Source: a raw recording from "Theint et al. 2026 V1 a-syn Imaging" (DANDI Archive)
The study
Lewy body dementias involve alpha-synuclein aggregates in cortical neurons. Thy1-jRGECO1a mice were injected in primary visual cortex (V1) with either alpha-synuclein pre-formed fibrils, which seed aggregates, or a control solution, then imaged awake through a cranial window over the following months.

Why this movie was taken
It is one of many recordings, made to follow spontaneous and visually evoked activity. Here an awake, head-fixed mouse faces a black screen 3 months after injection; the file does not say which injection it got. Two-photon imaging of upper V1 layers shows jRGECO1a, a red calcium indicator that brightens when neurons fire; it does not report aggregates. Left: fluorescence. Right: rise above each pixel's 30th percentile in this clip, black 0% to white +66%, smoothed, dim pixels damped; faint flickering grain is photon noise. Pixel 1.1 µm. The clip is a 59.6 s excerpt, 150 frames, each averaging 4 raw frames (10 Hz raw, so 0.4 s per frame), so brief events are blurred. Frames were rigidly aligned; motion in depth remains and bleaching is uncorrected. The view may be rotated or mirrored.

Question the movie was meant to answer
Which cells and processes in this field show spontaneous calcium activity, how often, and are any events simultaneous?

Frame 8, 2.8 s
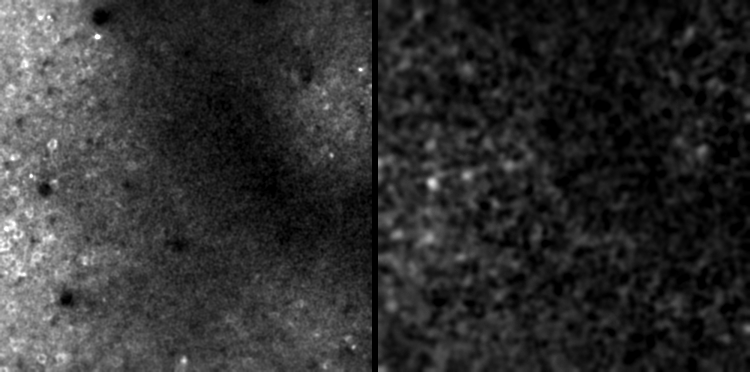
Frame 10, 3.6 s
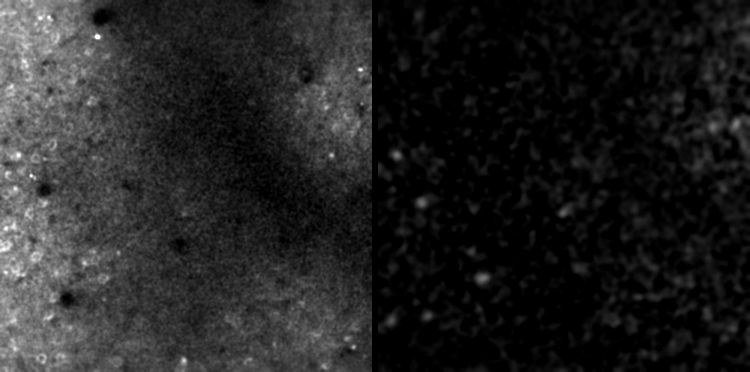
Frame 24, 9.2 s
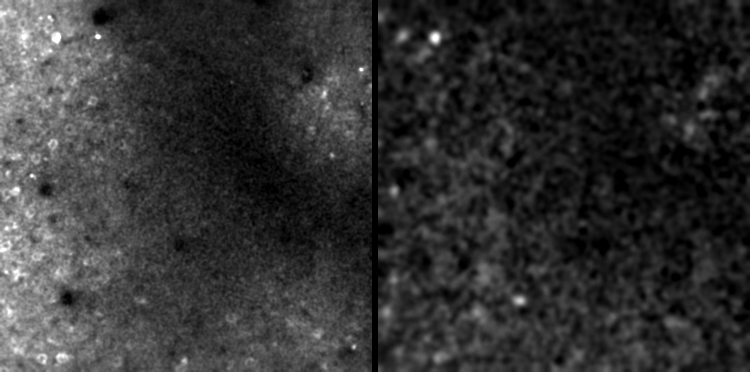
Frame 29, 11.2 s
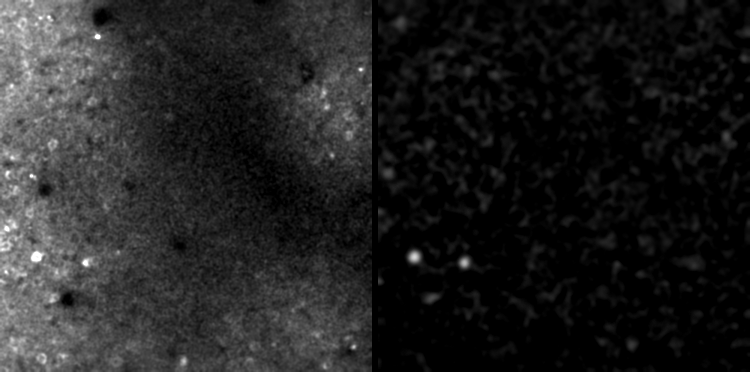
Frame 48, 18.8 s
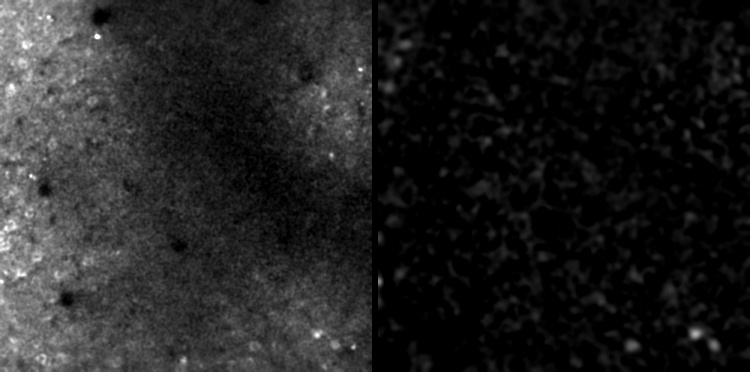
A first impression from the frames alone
Small distant ensemble fires together four times while the neuropil is quiet. Seen: the same four sites, spread over more than 400 µm, rise in the same frames at 6.8, 17.2, 18.8 and 22.0 s while the surrounding neuropil is low and a static punctum beside the pair does not change. In the sheets a further spot along the lower margin, near the pair, is faint at 6.8 s and clear at 18.8 s, so the group may be larger. Known: small co-active ensembles occur in spontaneous activity of awake V1. Inference: selective shared input or mutual connections, separate from the field-wide lifts. The margin cell outlasts the others, so they share onset but not duration. The pair may be one cell, which would reduce the group to three.

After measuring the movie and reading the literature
Distant brain cells fire together during quiet moments
In one minute of spontaneous activity in one awake mouse's visual cortex, the same four cells, up to about 475 micrometres apart, lit up together four times, each time while the surrounding tissue was relatively dim; chance and detectable image motion do not explain it, but the cause is untested.

The cause cannot be tested here: there is no behaviour record, no 10 Hz onset order, no full session and no stimulation. What can be tested is whether the cells fire together, and they do.

Four of four sites brighten in four of four named events (6.8, 17.2, 18.8, 22.0 s). These are a lower-corner pair, an upper soma and a cell cut by the left margin. Raw rises are 22-43%; the bright punctum beside the pair does not respond. The pair is two bodies, one of which also fires alone. Three of the four share a fifth event at 31.6 s, and two a sixth at 46.0 s. Two other sites join some events only. The margin cell is the weakest and lasts longest.

Chance does not explain it. A search of all 280 sites found this quadruple; none of 1000 circularly shifted data sets gave one, nor did any of 300 shuffles preserving each site's preference for low neuropil, at three thresholds. At a stricter threshold the margin cell drops and the quadruple is not found. Five other movies gave at most three shared frames. Image shifts are below 0.3 px and no excess of sites darkens. Depth was not recorded, so a small focus contribution is not excluded. Averaging means that 'together' is within 0.4 s.

The neuropil is lower than usual at all six events (1 of 149 nonzero shifts as low, post hoc). This is not population silence: active-site counts are ordinary. Nor is it a property of every member. Away from the events only the upper soma and margin cell remain among the most neuropil-anticorrelated sites (1st and 5th of 280); one of the pair is 55th and the other 217th. Just 6 of 45 low-neuropil frames carry an event, and one pair member and the lower-margin spot also fire when neuropil is high. Other movies show no excess of trough-preferring cells.

I infer selective shared input to a dispersed ensemble. Mutual connection, or a rest-preferring class driven by behavioural state, would look the same. Alpha-synuclein is not addressed, because the injection is unstated, and the group cannot be followed to this mouse's other two recordings, which show other tissue as far as registration tells.

The nearest known work opened is PMC8376248, which already establishes spontaneous ensembles in awake mouse visual cortex. Only the timing to neuropil dips would be new, and it rests on six events in one field. The source paper could not be opened. This is a clean example of a known phenomenon, with a weak lead attached.

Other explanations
1. Motion in depth brings sites into focus together: sub-pixel shifts, ordinary image correlation, no excess dips, puncta not rising together (one of five, p5, is z 2.8 at frame 44 only, and p4 2.3 at 48). No depth record, so not excluded; about 4-8%.
2. Coincidence found by looking: 0 of 1000 and 0 of 300 field-wide shuffles; under 1%. Not found at z>5.
3. One cell or its processes: A and B dissociate; S is 262-475 um from the rest. G is cut by the crop edge and could be a process; under 3% for the whole set, more for G alone.
4. A behavioural-state or rest-preferring cell class, without connections among members: fits S (6 of 6) and G (9 of 9 onsets at neuropil rank <0.3), not L (3 of 6). Not separable without behaviour; about 30%, overlapping the shared-input account.
5. Local subtraction creating the neuropil anticorrelation: raw rises and ROI-free neuropil argue against it for the events, but the coefficients may be inflated.

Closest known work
Nearest: PMC8376248 (opened, passages): ensembles in L2/3 of awake mouse visual cortex, spontaneous and evoked, tracked for weeks. Same: co-active groups in spontaneous activity of head-fixed awake mice. Differs: GCaMP6, no fibril study, no link to neuropil dips in the passages read. What is left as new here is only the possible timing to neuropil dips, unproven.
PMC11015011 (opened, passages): ensembles with an active and an inactivated part, during gratings. Differs: stimulus-driven.
PMC11934222 (opened, passages): minority of rat frontal pairs anticorrelated in nonREM, arising in UP states; cites Valero et al. 2021 for DOWN-state spiking (lead, not opened). Differs: sleep, electrodes.
PMC13171287 (opened, passages): soloists and choristers in macaque V1/V4. Differs: coupling of single cells, not a co-firing group.
PMC5519560 (opened, passages): V1 neuropil tracks mean population activity. Differs: no anti-neuropil group in passages read.
PMC8643497 (opened, passages): fibril-injected mice, S1, higher pairwise correlation during whisking, no difference when stationary. Differs: area, population average.
PMC11888233 (opened, passages): V1 rest/locomotion modules. Differs: no such ensemble in passages read.

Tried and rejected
Motion and focus: no sign, depth not measurable. Pair as one cell: rejected. Same field in the other mouse-408 movies: no match; a first registration failed its own positive control and was repeated with a working one. Field-wide burst: rejected, 5-9 ROI onsets at the four events, median 5. Trough preference alone as cause: rejected field-wide. Light-level dip: v1 and dark band do not dip consistently, but v2 and v3 average ranks 0.33 and 0.36, so a weak contribution is not excluded. Trough-firing as a feature of all four members: rejected, holds outside events only for S and G.
Processing: averaging four raw frames can merge onsets up to 0.3 s apart and hides order, so 'simultaneous' means within 0.4 s; it cannot create rises at separate places. Rigid alignment could move edges, affecting G most. The traces come from the fluorescence panel, not the dF/F panel, so its baseline and damping cannot make the events. The excerpt is 59.6 of 300 s, and all four full events fall in 16 s, so their rate over the session is unknown.

